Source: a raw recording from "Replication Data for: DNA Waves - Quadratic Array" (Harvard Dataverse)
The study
Cell-free polymer physics, with no cells or enzymes. The authors push solutions of purified, stained DNA through a square array of fixed micropillars and film them. DNA length (1 to about 166 kbp), concentration, buffer and pressure vary between recordings.

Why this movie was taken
It is one of a pressure series (25 to 1000 mbar listed) with phage lambda DNA (48.5 kbp), 400 ng/µL in 5x TE with beta-mercaptoethanol (inferred 3%). Nominal pressure here is 50 mbar; when it was switched on or off is unknown. Widefield fluorescence, 10x, single view, mid-array (inferred). Grey is DNA-bound dye (YOYO-1 per the paper); brightness roughly follows local DNA amount and illumination. Pillars and walls are dark. Single molecules are not resolved. 225 frames, 42.1 ms apart, 25.26 to 34.69 s into a 60 s recording; pairs of raw frames averaged. Contrast is fixed within this movie (gamma 0.8), not comparable with others. Scale about 1.60 µm/pixel (inferred); the stated 18 µm pitch does not match the visible dot spacing (about 71 pixels), so treat lengths cautiously. Flow direction is not recorded; fluid may pass several pillars between frames. The excerpt was not chosen for content and may be uneventful.

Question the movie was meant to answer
How is DNA fluorescence distributed among the pillars at this pressure, and does it change over time?

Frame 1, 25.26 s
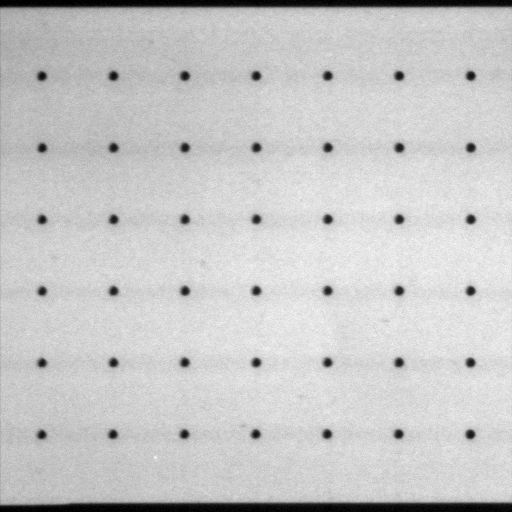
This is a cell-free polymer fluid: lambda DNA, a flexible 48.5-kbp double helix, pushed between fixed pillars. At 400 ng/µL the coils overlap, at about four times the overlap concentration for this solution in a related study (PMC10893274), so neighbouring chains interpenetrate and the solution is viscoelastic. Thermal motion keeps chains coiled. Shear near pillars and extension between them can stretch and align the chains, and the stretched chains store elastic stress. If flow deforms them faster than they relax, that stress can redirect the fluid and redistribute DNA. The pressure series probes when this happens. Here the pillars stand about 114 µm apart by the inferred scale, over six times wider than the 18 µm of the companion recordings checked, so chains meet far fewer obstacles.

At present the DNA fills the array almost evenly, with no strongly concentrated or depleted zones in the open lanes. Ragged bands, about 4% dimmer, run along each pillar row and join one pillar to the next. This suggests that flow runs along the rows and that DNA is mildly depleted in the pillars' merged wakes, though chain alignment altering the dye signal could contribute. Neither flow sense nor speed can be read from one frame. The broad dimming toward one corner crosses many rows and is probably uneven illumination.

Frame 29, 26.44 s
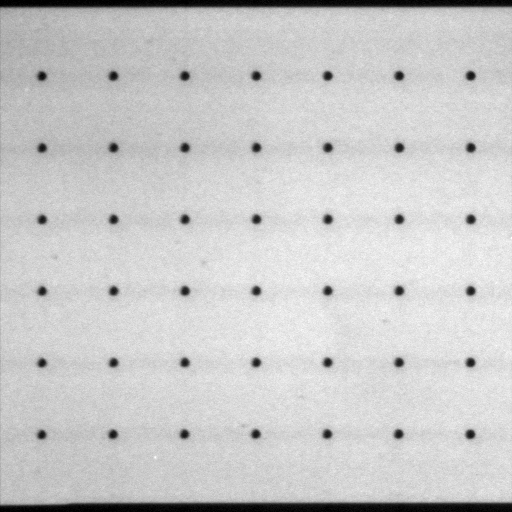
The DNA solution is in a statistically steady flow: the average pattern holds while the material forming it keeps being replaced. Faint DNA-rich and DNA-poor patches drift along the rows from the first toward the seventh pillar, at about one pillar spacing per second in the open lanes (about 120 µm/s by the inferred scale) and about a fifth slower along the pillar rows. A small bright particle beside an outer row confirms this, moving from the fifth pillar to just past the sixth. Drag on the pillars' surfaces probably holds back the fluid that threads each row. The pillars and stuck specks stay put, so this is not stage drift.

Every row keeps its dim band, no wider or deeper than before, and the lanes stay nearly even, with no DNA-rich wave or cleared zone. At this pressure any elastic stress in the stretched chains is apparently not reorganising the DNA across rows. The steady bands still fit either mild depletion or chain alignment. Stopping the flow could separate them: alignment should fade as chains recoil, probably within seconds, whereas slow diffusion would erase depletion much later.

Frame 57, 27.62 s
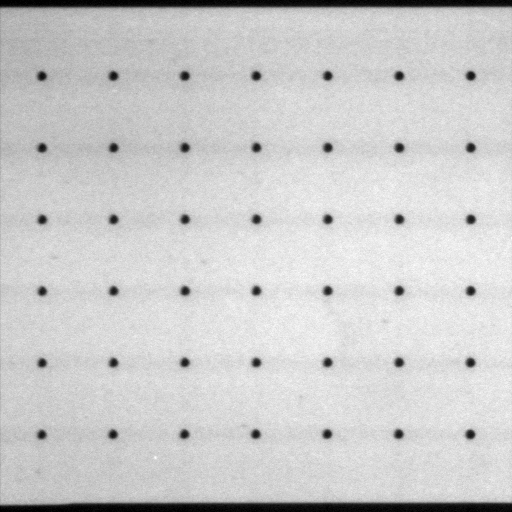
The DNA solution stays in the same statistically steady flow. Patches in the open lanes are carried along recognisably for more than a second, whereas those in the pillar rows lose most of their resemblance within about half a second. Near a pillar, fluid slows, divides and speeds up again, and the slower row fluid is sheared against the faster lanes, so patches there are probably smeared and reshuffled. The bands neither deepen nor spread, giving no sign that elastic stress is building up into a larger rearrangement.

Three particles share the forward motion: one beside the outer row leaves past the seventh pillar, one on the other side of that row reaches the second, and a fainter one passes the second in a lane farther across.

The lane beside one side wall carries drifting patches only slightly stronger than elsewhere, and dimmer light there could exaggerate them. Elsewhere, a slightly dim, curved streak crosses a lane between two pillar rows and holds its place. DNA patches pass through it without slowing, so a surface deposit or uneven illumination is more likely than anything made of moving DNA.

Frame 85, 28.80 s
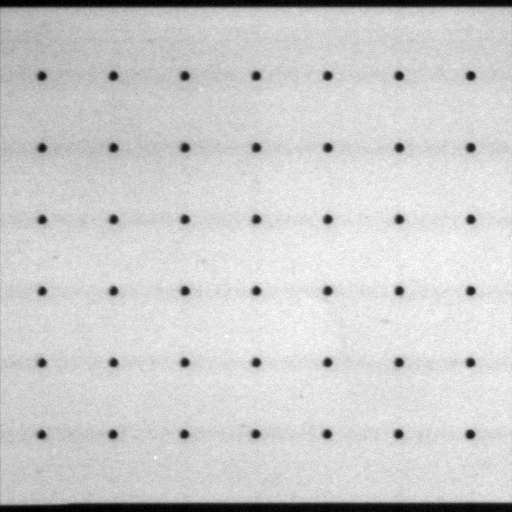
The DNA solution has not visibly changed state: chains keep flowing at the same pace through a pattern that itself stays steady. Each pillar row keeps its dim band at the same width and depth, and the lanes stay nearly even, with only fine drifting patches.

The time that matters for elastic stress is how long a chain takes to go from one pillar to the next, because each chain carries its stress with it. That transit lasts about one second in the lanes and somewhat longer in the rows, close to the 1.43 s relaxation time measured for this DNA in related work (PMC10893274). Chains disturbed at one pillar could therefore reach the next only partly recoiled. Any such memory has produced no growing depletion or DNA-rich wave here.

Fluorescence creeps up by about 1% over this interval, in lanes and bands alike. DNA moving between regions would brighten some at the expense of others, so slowly changing illumination is more likely.

The curved streak between two rows holds its place. That still favours a surface deposit or uneven illumination over DNA carried by the flow.

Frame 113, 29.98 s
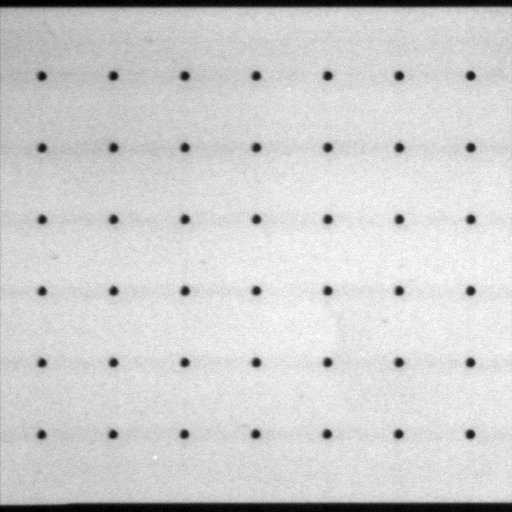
The DNA solution has not visibly changed state: each pillar row keeps its dim band, and patches continue along the rows at the same two paces, faster in the lanes and slower between pillars. Two bright particles ride with the lane fluid. One, beside the outer row, goes from just past the third pillar to midway between the fourth and fifth; the other, in a lane between two inner rows, goes from beyond the third nearly to the fifth. Both keep to straight paths parallel to the rows, so the flow shows no swaying or crossing from row to row.

No bright pocket of DNA gathers in front of any pillar. In a sparse array of similar spacing, vortices at higher flow speeds collect DNA upstream of pillars and shed it as blobs, which disturb pillars downstream but not neighbouring rows (PMC10893274). Nothing like that happens here, so the flow is probably below the onset of that instability.

The curved streak between two rows stays in place. It looks faint at 28.80 s and clearer later, but its average contrast does not change; patches drifting across it and noise explain the flicker.

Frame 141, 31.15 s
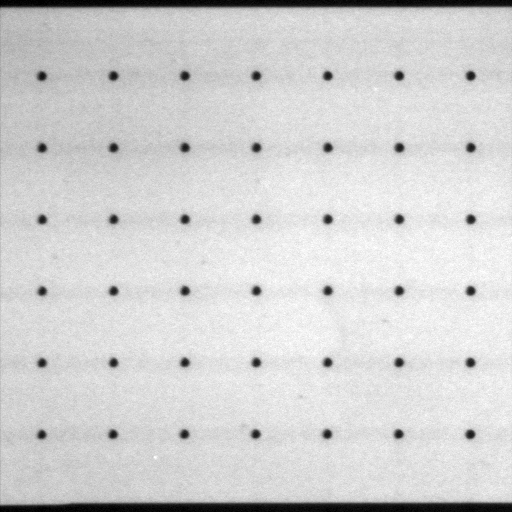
The DNA solution has not visibly changed state. Patches keep drifting from the first toward the seventh pillar, and no DNA-rich wave or cleared zone forms across the lanes.

The bands stay almost continuous along the rows: they are slightly deeper just downstream of each pillar and settle by mid-gap to about 4% below the lanes, without recovering further before the next pillar. Most of the disturbance left by one pillar therefore survives until the next. For aligned chains, that would require transit between pillars to be shorter than, or comparable with, relaxation; for depleted DNA, it would require only that mixing and diffusion be slow. Continuity therefore does not separate the two explanations.

The flow now tests the curved streak directly. A bright particle carried down that lane passes the fifth pillar and crosses the streak at about 30.3 s, without slowing, turning or changing its path. DNA patches cross it just as freely. The streak therefore does not mark a vortex or a barrier to flow. A thin deposit on the floor or ceiling, or uneven illumination, is now the better explanation.

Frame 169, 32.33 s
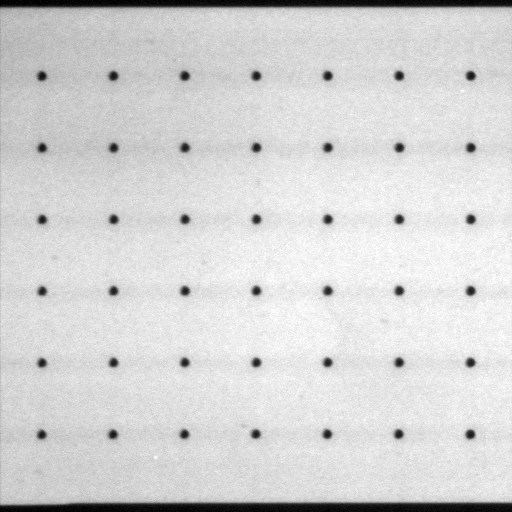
The DNA solution keeps flowing steadily along the rows, and two small bright particles make its pace plain. One is carried along the edge of an outer pillar row: it starts between the fifth and sixth pillars, passes the sixth and nearly reaches the seventh. The other, in a lane between two inner rows, passes the sixth and seventh and is about to leave. Both advance at about one pillar spacing per second, from the first toward the seventh pillar. They could be dust or DNA clumps.

The DNA patches in the lanes around them move at the same speed, so the particles are not lagging behind the visible DNA. Patches in the bands are slower, by about a fifth, because the pillars hold that fluid back. Transit from one pillar to the next thus takes about a second in the lanes and longer within a row, comparable with the chains' relaxation time, so some stretch could survive to the next pillar without all of it doing so. The bands and lanes are otherwise unchanged, with no DNA-rich wave.

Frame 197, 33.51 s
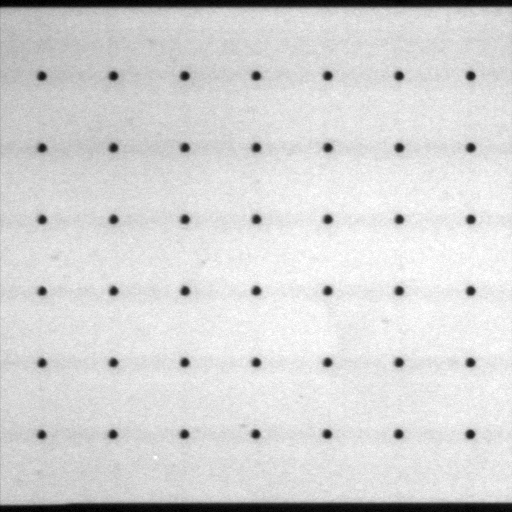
The DNA solution keeps flowing along the rows without a visible change of state. The bright particle in the outer row passes the seventh pillar and leaves the view at about 33.0 s, as expected for cargo moving about one pillar spacing per second. The particle in the inner lane has just left too, and a fainter one has entered that lane at about 32.3 s and lies between the first and second pillars. DNA patches move the same way in every lane and row, so the whole array shares one flow direction. The bright speck in the opposite wall lane does not move, so it is probably stuck to a surface and says nothing about the flow.

The chains still form a faint, almost continuous band along every row. A few weak dim spots appear in the lanes, but they are no stronger than the usual flicker, so they are not evidence of DNA crossing between rows. Local disturbance is probably still being carried downstream from pillar to pillar, without elastic stress organising it into a wave. The curved streak stays in its lane with the same average contrast, as expected for a fixed surface or lighting feature.

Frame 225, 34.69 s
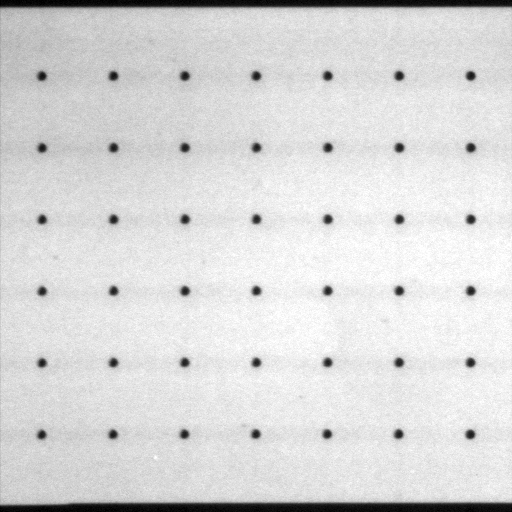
The DNA solution ends the recording in the same statistically steady flow: each pillar row keeps its faint dim band, patches drift along at an unchanged pace, and the lanes stay nearly even. The faint particle in the inner lane moves from between the first and second pillars to about the third, again close to one spacing per second, so flow has not slowed by the end.

Over these 9.4 s, DNA fluorescence therefore varies mainly between rows and lanes and fluctuates locally, with no travelling wave. Overall brightness climbs steadily, by about a tenth since 25.26 s. Lanes and bands gain in the same proportion, so the distribution of DNA among the pillars does not change; lamp drift is the likely cause, though a slow rise in DNA or bound dye is not excluded. At 50 mbar, chains are probably disturbed at each pillar and carried to the next before fully recovering, while elastic stress stays too weak or too local to reorganise DNA across rows. Depletion and chain alignment both remain possible causes of the bands.

The curved streak looks like an edge between slightly brighter and dimmer regions. Its fixed place and contrast, with DNA passing straight through, favour a surface or illumination feature.

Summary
Purified lambda DNA forms overlapping, flexible coils that flow between pillars can stretch and thermal motion recoils. Stretched chains store elastic stress, which may redistribute DNA if deformation outpaces relaxation. From 25.26 to 34.69 s the solution stayed in a statistically steady flow. DNA patches and several bright particles were carried from the first toward the seventh pillar at about one pillar spacing per second in the open lanes (about 120 µm/s by the inferred scale) and about a fifth slower along the pillar rows. Each row kept a faint dim band, and lanes stayed nearly even.

The brightest particle entered beside an outer row at about 26.1 s and left at about 33.0 s; another crossed an inner lane in nearly the same time and passed straight through a fixed, curved streak. Transit between pillars takes about a second or slightly more, comparable with the 1.43 s relaxation time measured for this DNA in related work (PMC10893274). Stretched chains could reach the next pillar before fully recoiling, but stretch itself was not seen.

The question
Largely answered for this excerpt. DNA fluorescence is nearly even across lanes and about 4% lower in almost continuous bands along every pillar row. The bands are slightly deeper just downstream of each pillar and do not deepen with time. Fine patches drift and fluctuate by under 1%, but no travelling DNA wave, DNA blob at a pillar or exchange between rows appears. Overall brightness rises steadily by about a tenth, equally in lanes and bands, so the distribution is constant although the average is not. The pillars here are about six times farther apart than in the companion 25, 100 and 500 mbar recordings, so pressure alone cannot explain differences from those. In a sparse array of similar spacing, flow was mostly uniform, with vortices and blob shedding only at higher speeds (PMC10893274). The movie cannot tell lower DNA amount from altered dye signal in aligned chains, and it shows neither flow onset nor the rest of the recording.

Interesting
1. DNA bands persist between pillars. Chains may arrive at each pillar still aligned, or depleted fluid may remain unmixed. Near continuity is clear; cause is uncertain. Polarised fluorescence would test alignment; stopping flow would test whether bands fade on the relaxation time or persist, as expected for slow diffusion.

2. DNA moves slower in the rows, and its patches lose their identity there within about half a second, while lane patches stay recognisable for about three seconds. Pillar drag and shear between row and lane fluid probably cause both. The difference is clear, the mechanism inferred. Tracer beads imaged at several depths would map the velocity.

3. Fluorescence rises by about a tenth over 9.4 s, in a straight line and equally everywhere. Lamp drift fits best; more DNA or dye arriving is not excluded, and simple bleaching would dim it. I am sure of the rise, less sure of its source. A fluorescent reference slide and an unpressurised DNA control would help.

